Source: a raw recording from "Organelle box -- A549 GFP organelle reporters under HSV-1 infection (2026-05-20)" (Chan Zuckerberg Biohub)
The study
Live A549 human lung adenocarcinoma cells, each well carrying one of eight GFP organelle markers, were left uninfected or given mCherry-tagged herpes simplex virus 1 (HSV-1) at MOI 3 and imaged on a spinning-disk confocal every 3 h.

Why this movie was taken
It is one of 9 uninfected control fields (well D3) for the COG8 marker, for comparison with 16 infected fields (well C3). It was not chosen for any event. Top left: GFP-COG8, a Golgi marker, as a maximum projection that may not span the full cell depth. Top right: label-free phase computed from brightfield, one plane. Bottom left: the viral mCherry channel, one plane; no virus was added to this well. Bottom right: Hoechst (DNA), one plane. Eight frames, 0 to 21 h after virus was added to the infected wells; 0.349 µm per pixel. Contrast is fixed, gamma 0.7, and the brightest parts can saturate. Bleaching, drift and focus are uncorrected. Cells can move, divide or detach unseen between frames. Fields of one well may overlap and are not independent replicates.

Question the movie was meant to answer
Without virus, do the COG8 signal, the nuclei and the cell layer change over 21 h, and if so how?

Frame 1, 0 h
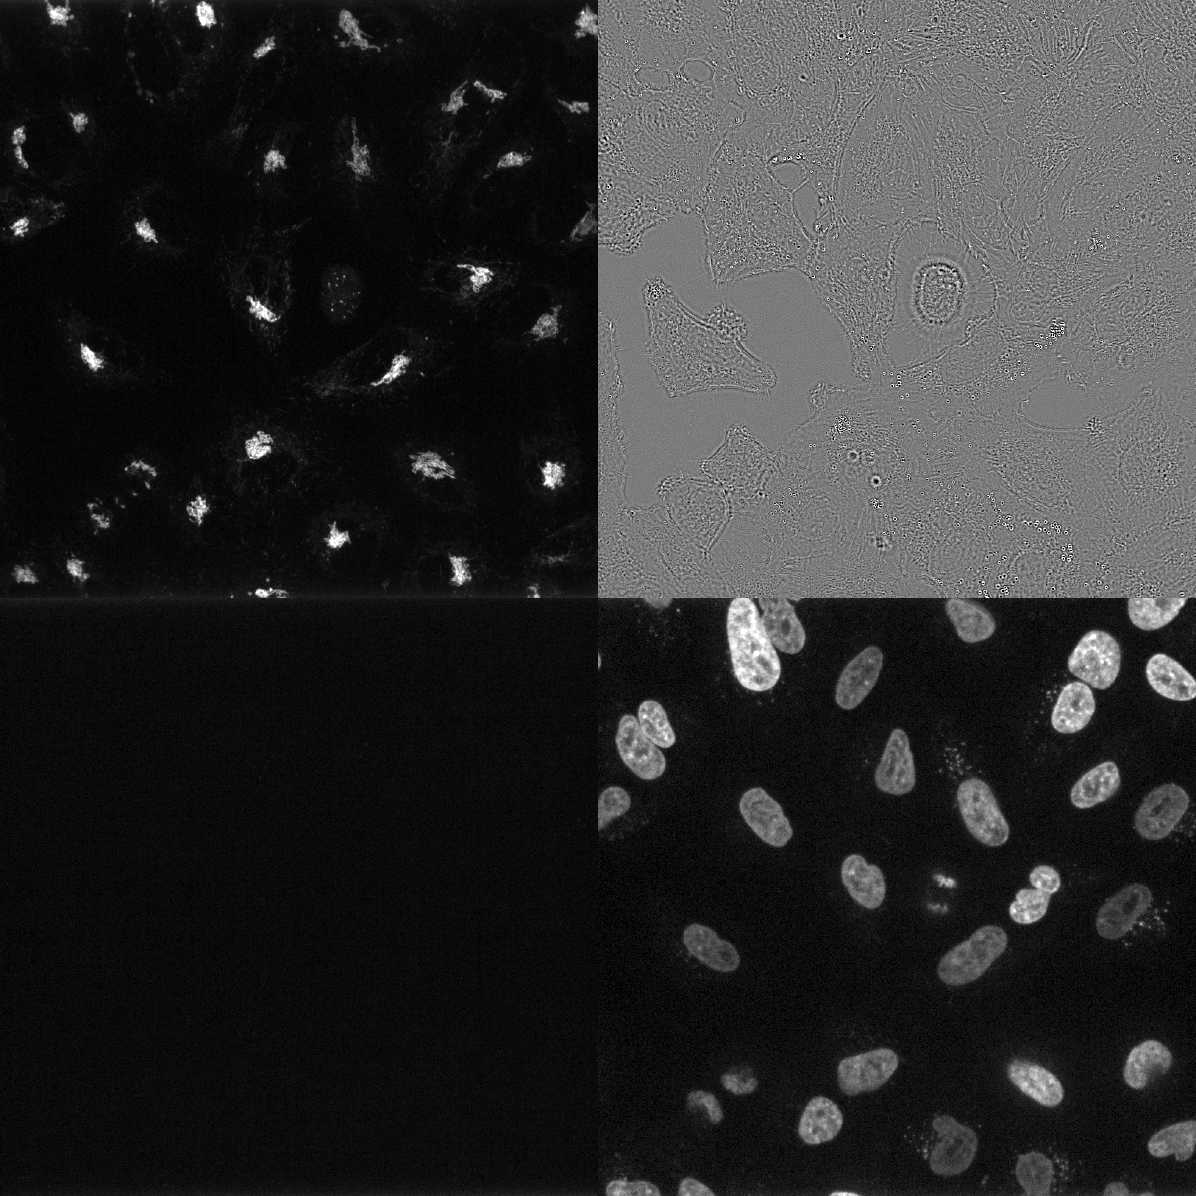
These A549 cells are a spread, subconfluent epithelial sheet in which GFP-COG8 reports the Golgi. COG8 belongs to the conserved oligomeric Golgi complex, which in other work tethers vesicles returning enzymes to earlier cisternae. Interphase cells normally gather their stacks into a ribbon near the centrosome using microtubules and dynein, then take it apart for division. HSV-1 also remodels Golgi membranes in many cells, so this uninfected well shows how much change growth and division cause alone.

At 0 h most cells are in interphase, each with a compact COG8-positive ribbon against one side of an oval, smoothly stained nucleus. One cell is in anaphase: its rounded body holds two separated chromosome sets, and its COG8 signal has become a faint haze with small specks, as expected of a disassembled mitotic Golgi. Toward the lower left, two small, close nuclei accompanied by scattered COG8 fragments are probably daughters just out of mitosis, rebuilding their ribbons. Some cells also hold Hoechst-positive specks beside the nucleus, perhaps dye in lysosomes. The sheet still has cell-free gaps, with one cell standing alone in the largest, so it has room to spread. The viral channel is dark, consistent with no infection.

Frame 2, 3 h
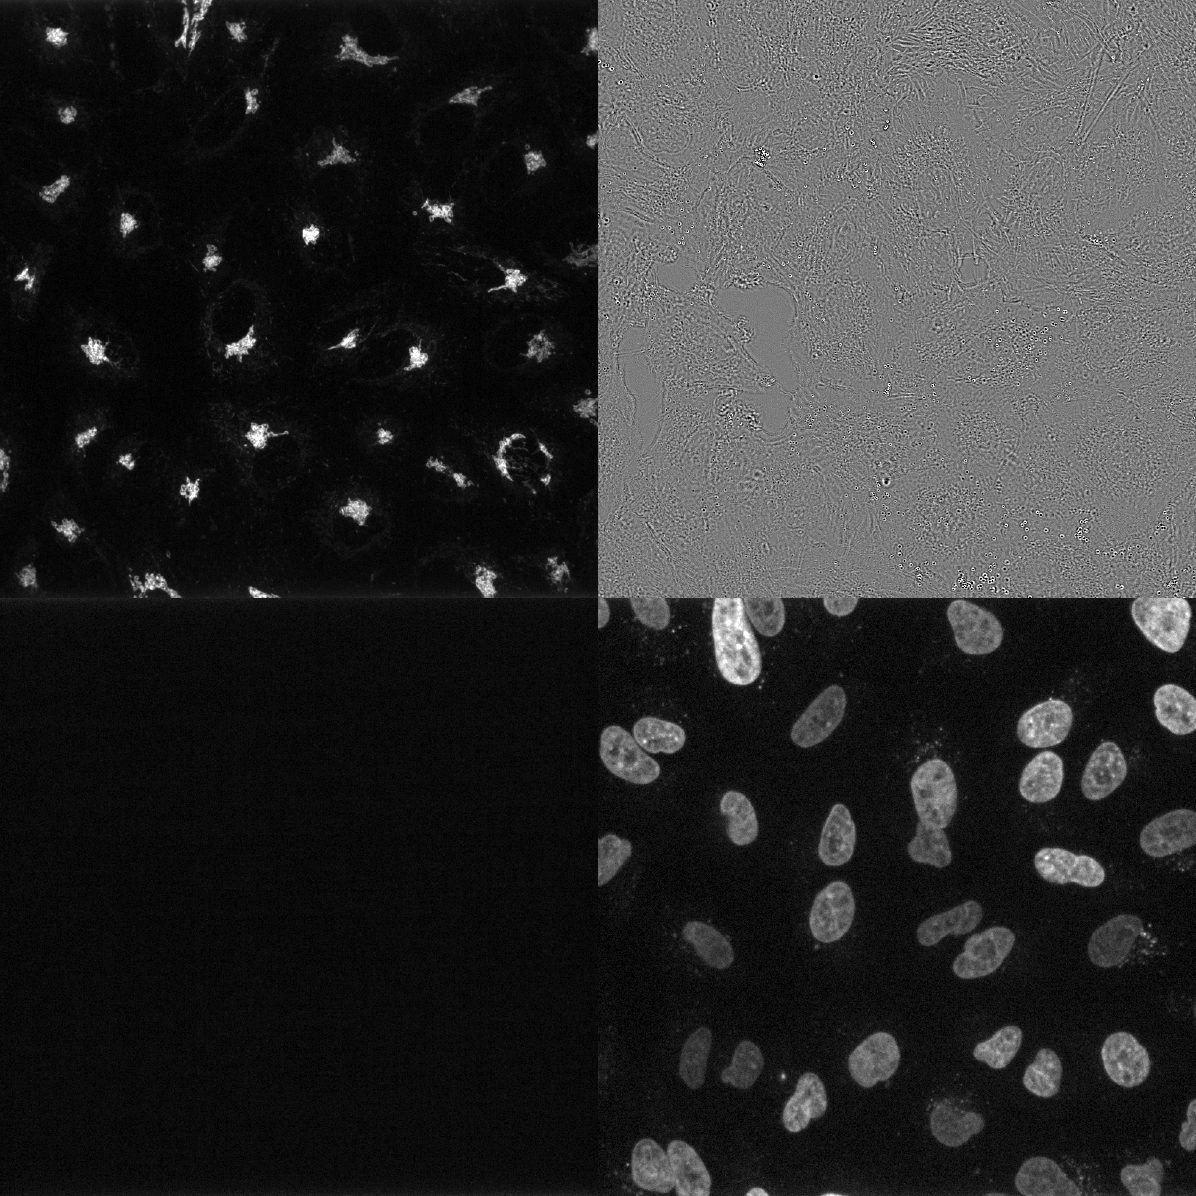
The cells that were dividing at 0 h have left mitosis and rebuilt their Golgi, so mitotic disassembly is fully reversed within 3 h here. The anaphase cell is gone. Two dimmer nuclei now lie beyond either end of its former division axis and are probably its daughters, each beside a compact COG8 cluster; one nucleus is angular and the other elongated, so neither has yet regained a plain oval. The lower-left pair has also gathered its scattered fragments into one ribbon per cell. Microtubule- and dynein-driven clustering probably did this.

Toward the lower right, one bright nucleus seems to have been replaced by two smaller, lobed ones, each with its own COG8 signal, probably a division between frames. In its neighbour, COG8 has spread from one side into a broken ring around an intact nucleus; this could be ribbon unlinking before mitosis, but infection is not needed to produce it.

The sheet has spread into most of its cell-free space, which falls from about 10% of the field to about 2%, and the lone cell now touches neighbours. The viral channel remains dark.

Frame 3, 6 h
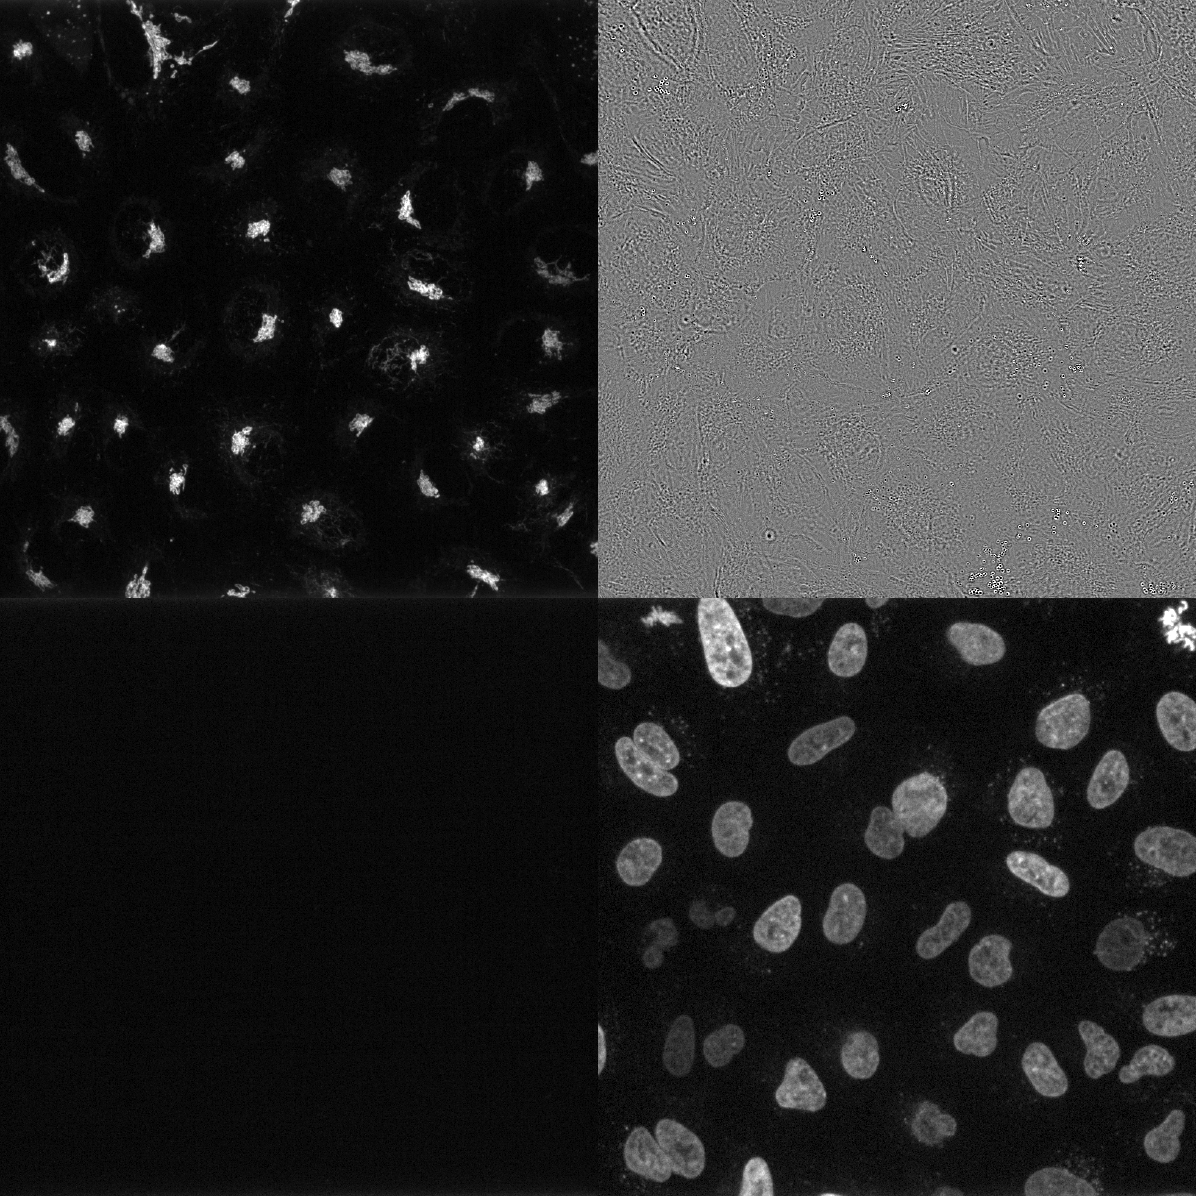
The sheet keeps proliferating, and the COG8-positive Golgi keeps cycling between ribbon and fragments without virus. Two cells at the upper edge are now in mitosis, with condensed Hoechst-bright chromosomes, one set resembling a metaphase plate. Their Golgi has dispersed, leaving faint haze or specks; mitotic kinases probably drove this.

The ring-like Golgi at 3 h now looks premitotic: its single nucleus has been replaced by two lobed ones, each beside a small compact COG8 cluster. The cell that stood alone in the gap at 0 h has probably divided too: its single dim nucleus and compact ribbon at 3 h have given way to two dimmer nuclei. Both are broken into lobes, with weak, scattered COG8, so nuclear and Golgi reassembly may be unfinished; chromosome missegregation could also explain the lobing.

Lobing can also resolve. Right of centre, a bright nucleus made of two lobes joined at a waist at 0 and 3 h is now one smooth, elongated body of similar area, still with a single ribbon.

A few interphase cells spread COG8-positive strands around intact nuclei, perhaps from ribbon loosening, but not every such cell need be about to divide. Spreading cells have closed the large gap, leaving no sizeable cell-free area, and the viral channel stays dark.

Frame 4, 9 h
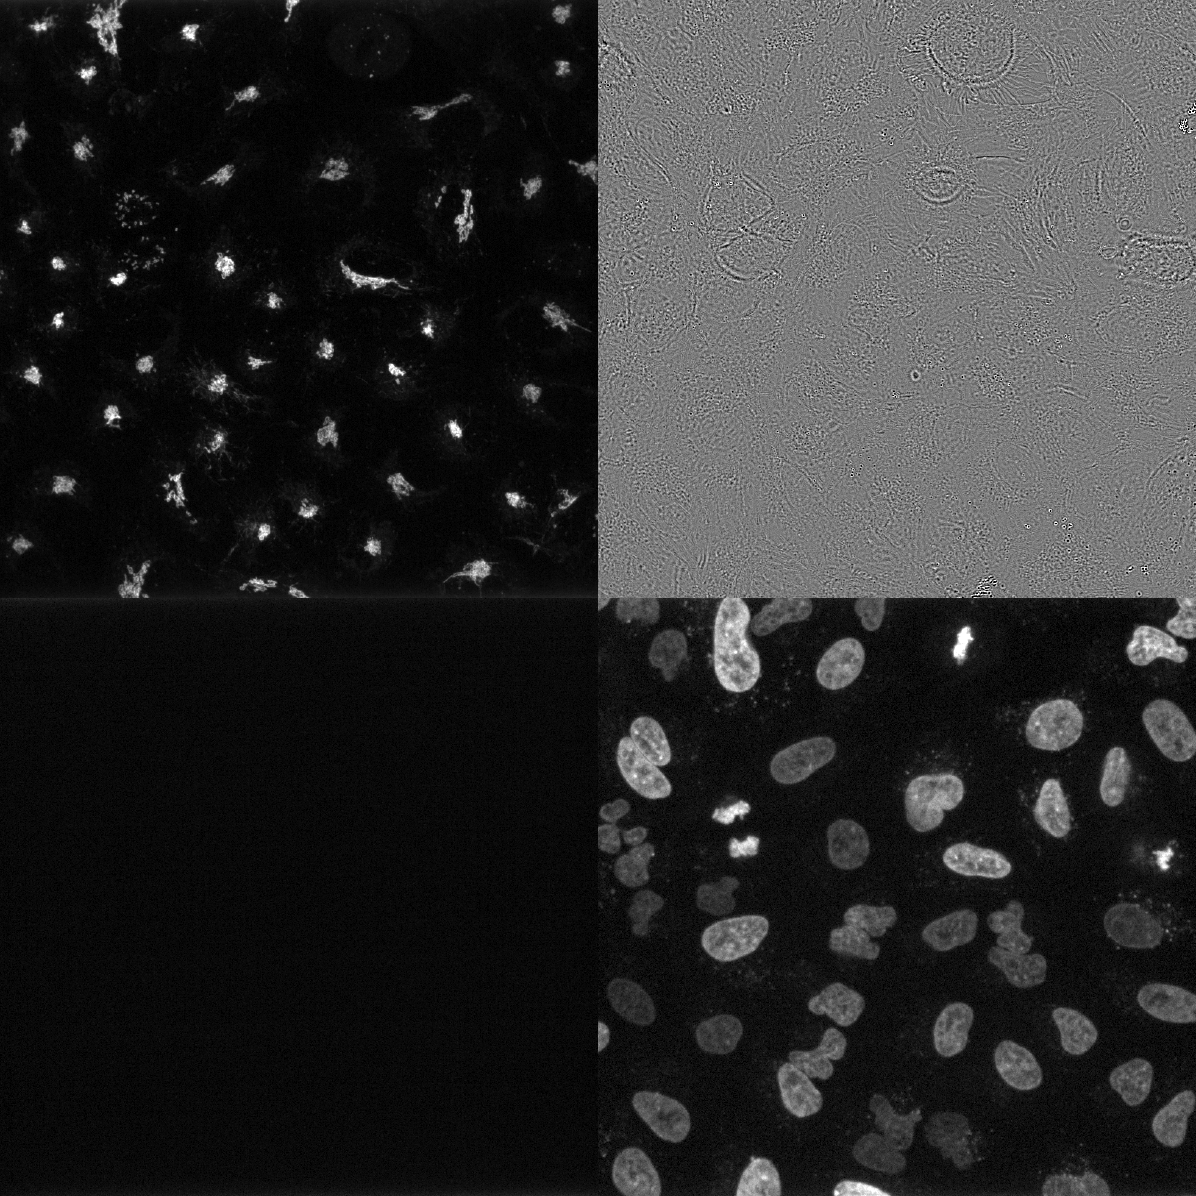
Division has intensified without virus, and this frame catches successive stages of Golgi inheritance. One rounded cell near the upper edge is in metaphase with COG8 reduced to haze and a few specks. Left of centre, another is in late anaphase or telophase, constricting between two chromosome sets, each surrounded by COG8 puncta. Golgi membrane is probably re-forming as mini-stacks in each daughter before microtubules gather it. A third cell, at the right edge, has condensed chromosomes and almost no visible COG8.

At least two cells with loosened COG8 strands at 6 h have been replaced by pairs of lobed nuclei, supporting ribbon loosening before mitosis. The metaphase and telophase cells had compact ribbons at 6 h, however, so loosening need not begin hours ahead.

The weak COG8 of the dim 6 h pair has condensed, although its nuclei remain lobed. The lower-right daughters have smoothed, so lobing is often transient, favouring normal nuclear re-expansion over missegregation there. The viral channel stays dark.

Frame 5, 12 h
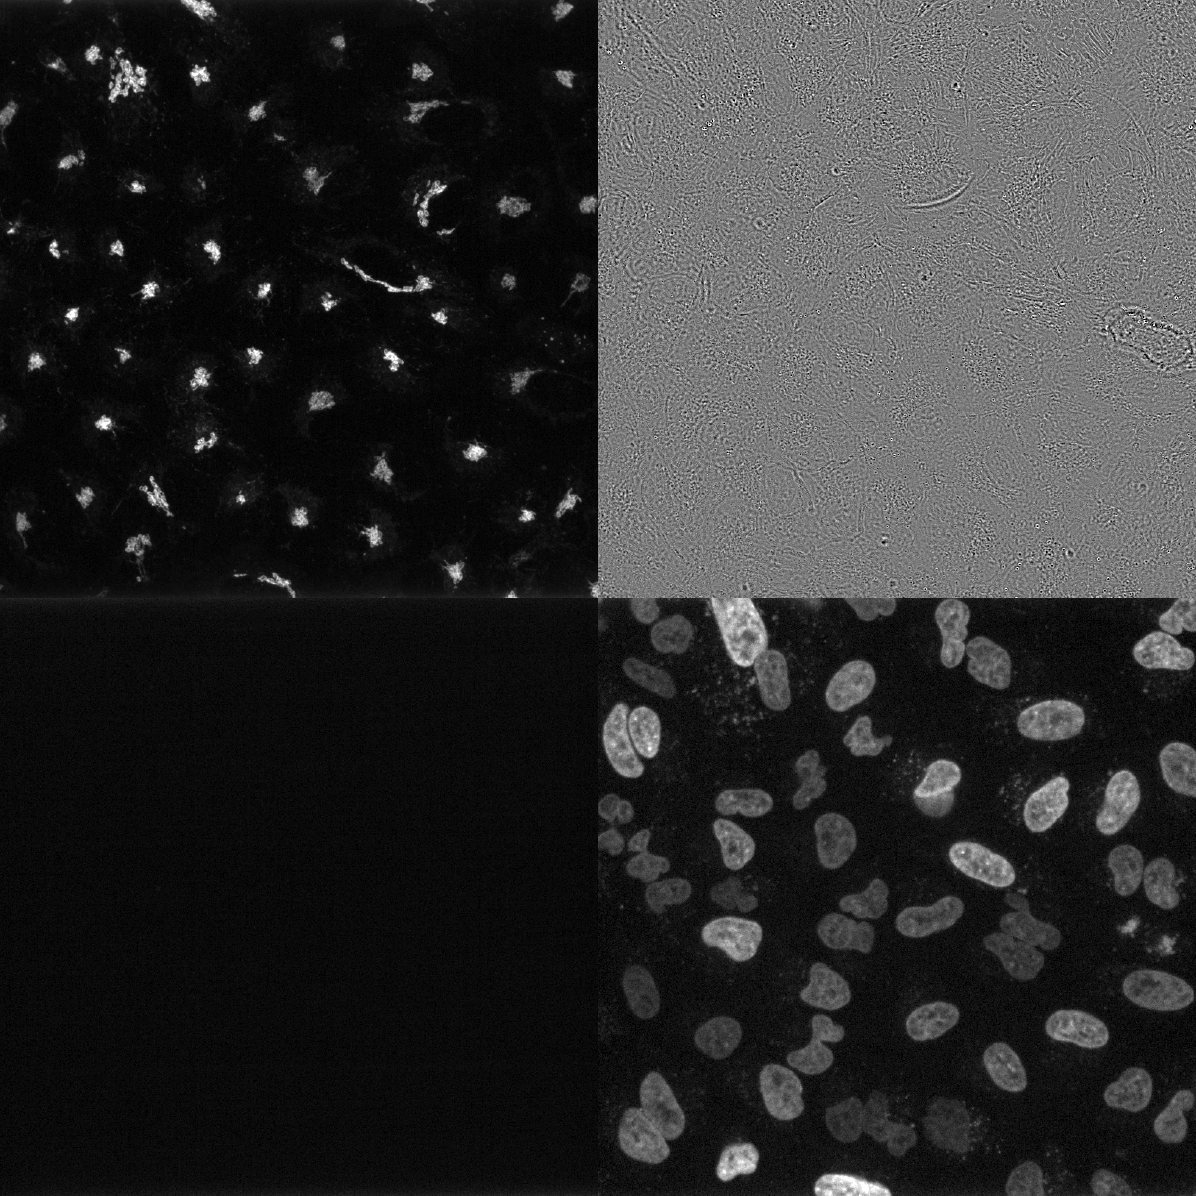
The three mitotic cells of 9 h have probably all completed division, and Golgi inheritance is again restored within one 3 h interval. Two separate nuclei now sit at each site. The COG8 puncta of the telophase cell have become one compact cluster per daughter, probably gathered by dynein along regrown microtubules.

Near the right edge, a cell that at 9 h had an intact nucleus and a gathered COG8 patch with one thin tail is now in late anaphase or telophase: its body is rounded and elongated, two chromosome sets have separated, and only faint COG8 specks remain. A ribbon can therefore look intact less than 3 h before the chromosomes part. Its Hoechst looks dim, but its nucleus was already among the faintest in the sheet before division, so weak dye loading probably explains much of this; one set is also blurred, perhaps lying off the focal plane.

Above centre, one oval nucleus has given way to two lobed ones with weak COG8, probably new daughters still rebuilding.

Several lobed pairs from 9 h remain lobed, and in one a rounded bud stays joined to its nucleus, so re-expansion is slow there and missegregation stays possible. The viral channel remains dark.

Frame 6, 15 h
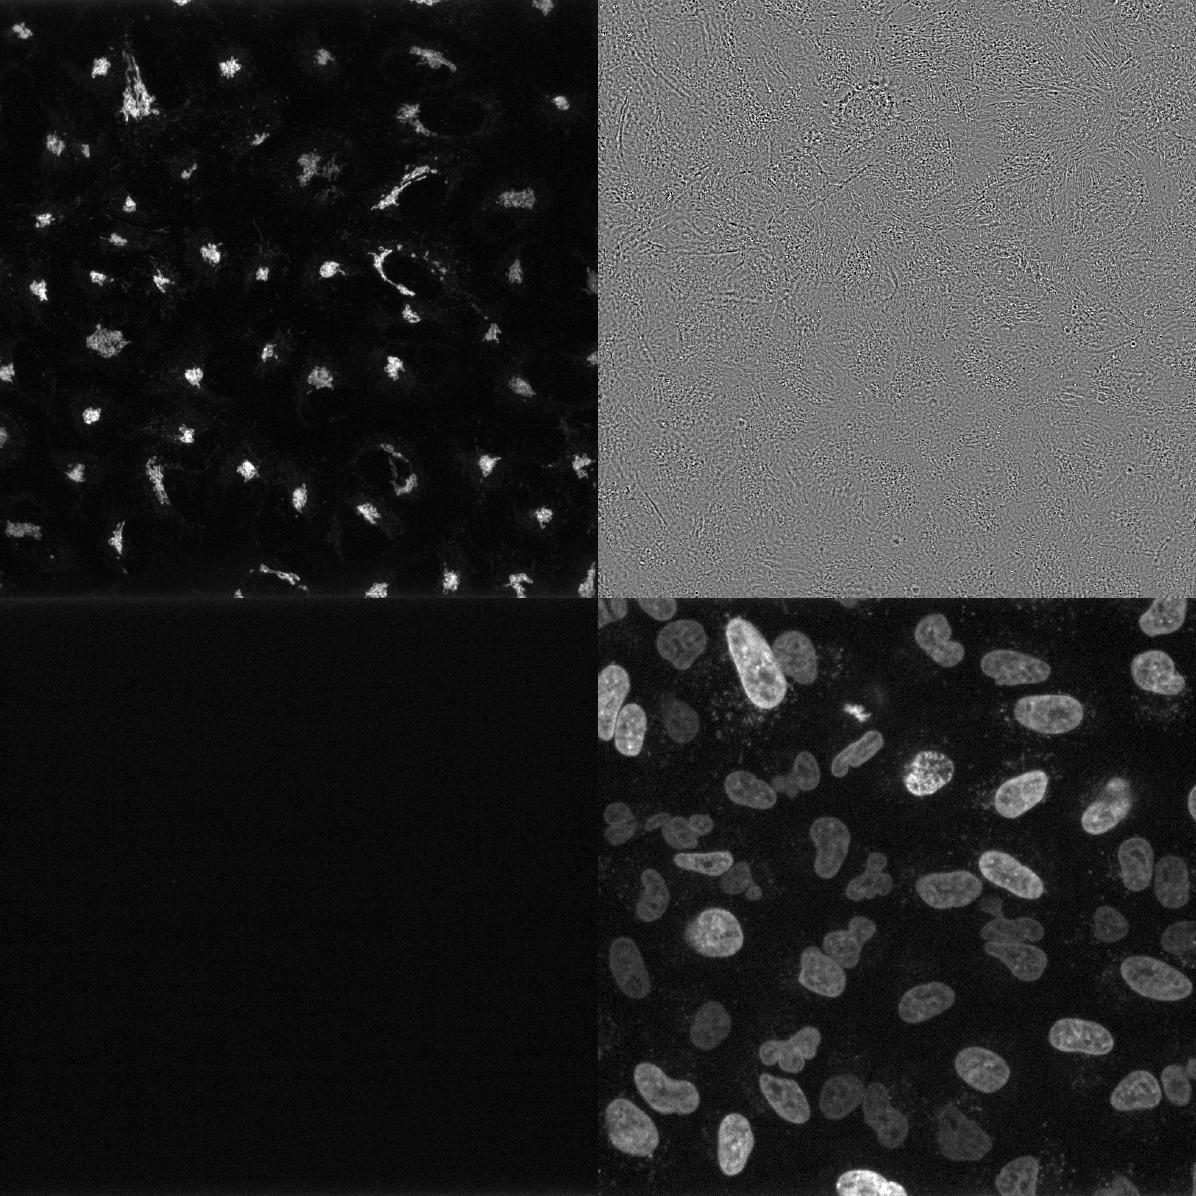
Without virus, cells keep entering mitosis, and this frame catches Golgi disassembly as it begins. Above centre, a nucleus that was folded and bright at 12 h now shows coarse, Hoechst-bright chromatin within a still-defined outline, consistent with prophase. Its COG8 has opened from one patch into looser pieces and strands covering about half as much area again, with little loss of brightness, so the ribbon is probably unlinking under mitotic kinases before full vesiculation. In other cells, unlinking of the ribbon in G2 is required for entry into mitosis [PMC10941482]. A nearby cell with an oval nucleus and compact ribbon at 12 h has rounded up around a metaphase-like plate and lost nearly all distinct COG8, confirming that dispersal can take under 3 h.

The late mitotic cell near the right edge has probably finished dividing: two small, dim nuclei sit there, each near a COG8 cluster.

Two other cells wrap COG8 in broken rings around intact nuclei; whether they will divide is unclear. Of the new daughters above centre, one nucleus has smoothed while its partner remains lobed. Other older lobed nuclei also persist, so slow re-expansion or missegregation both remain possible. The viral channel stays dark.

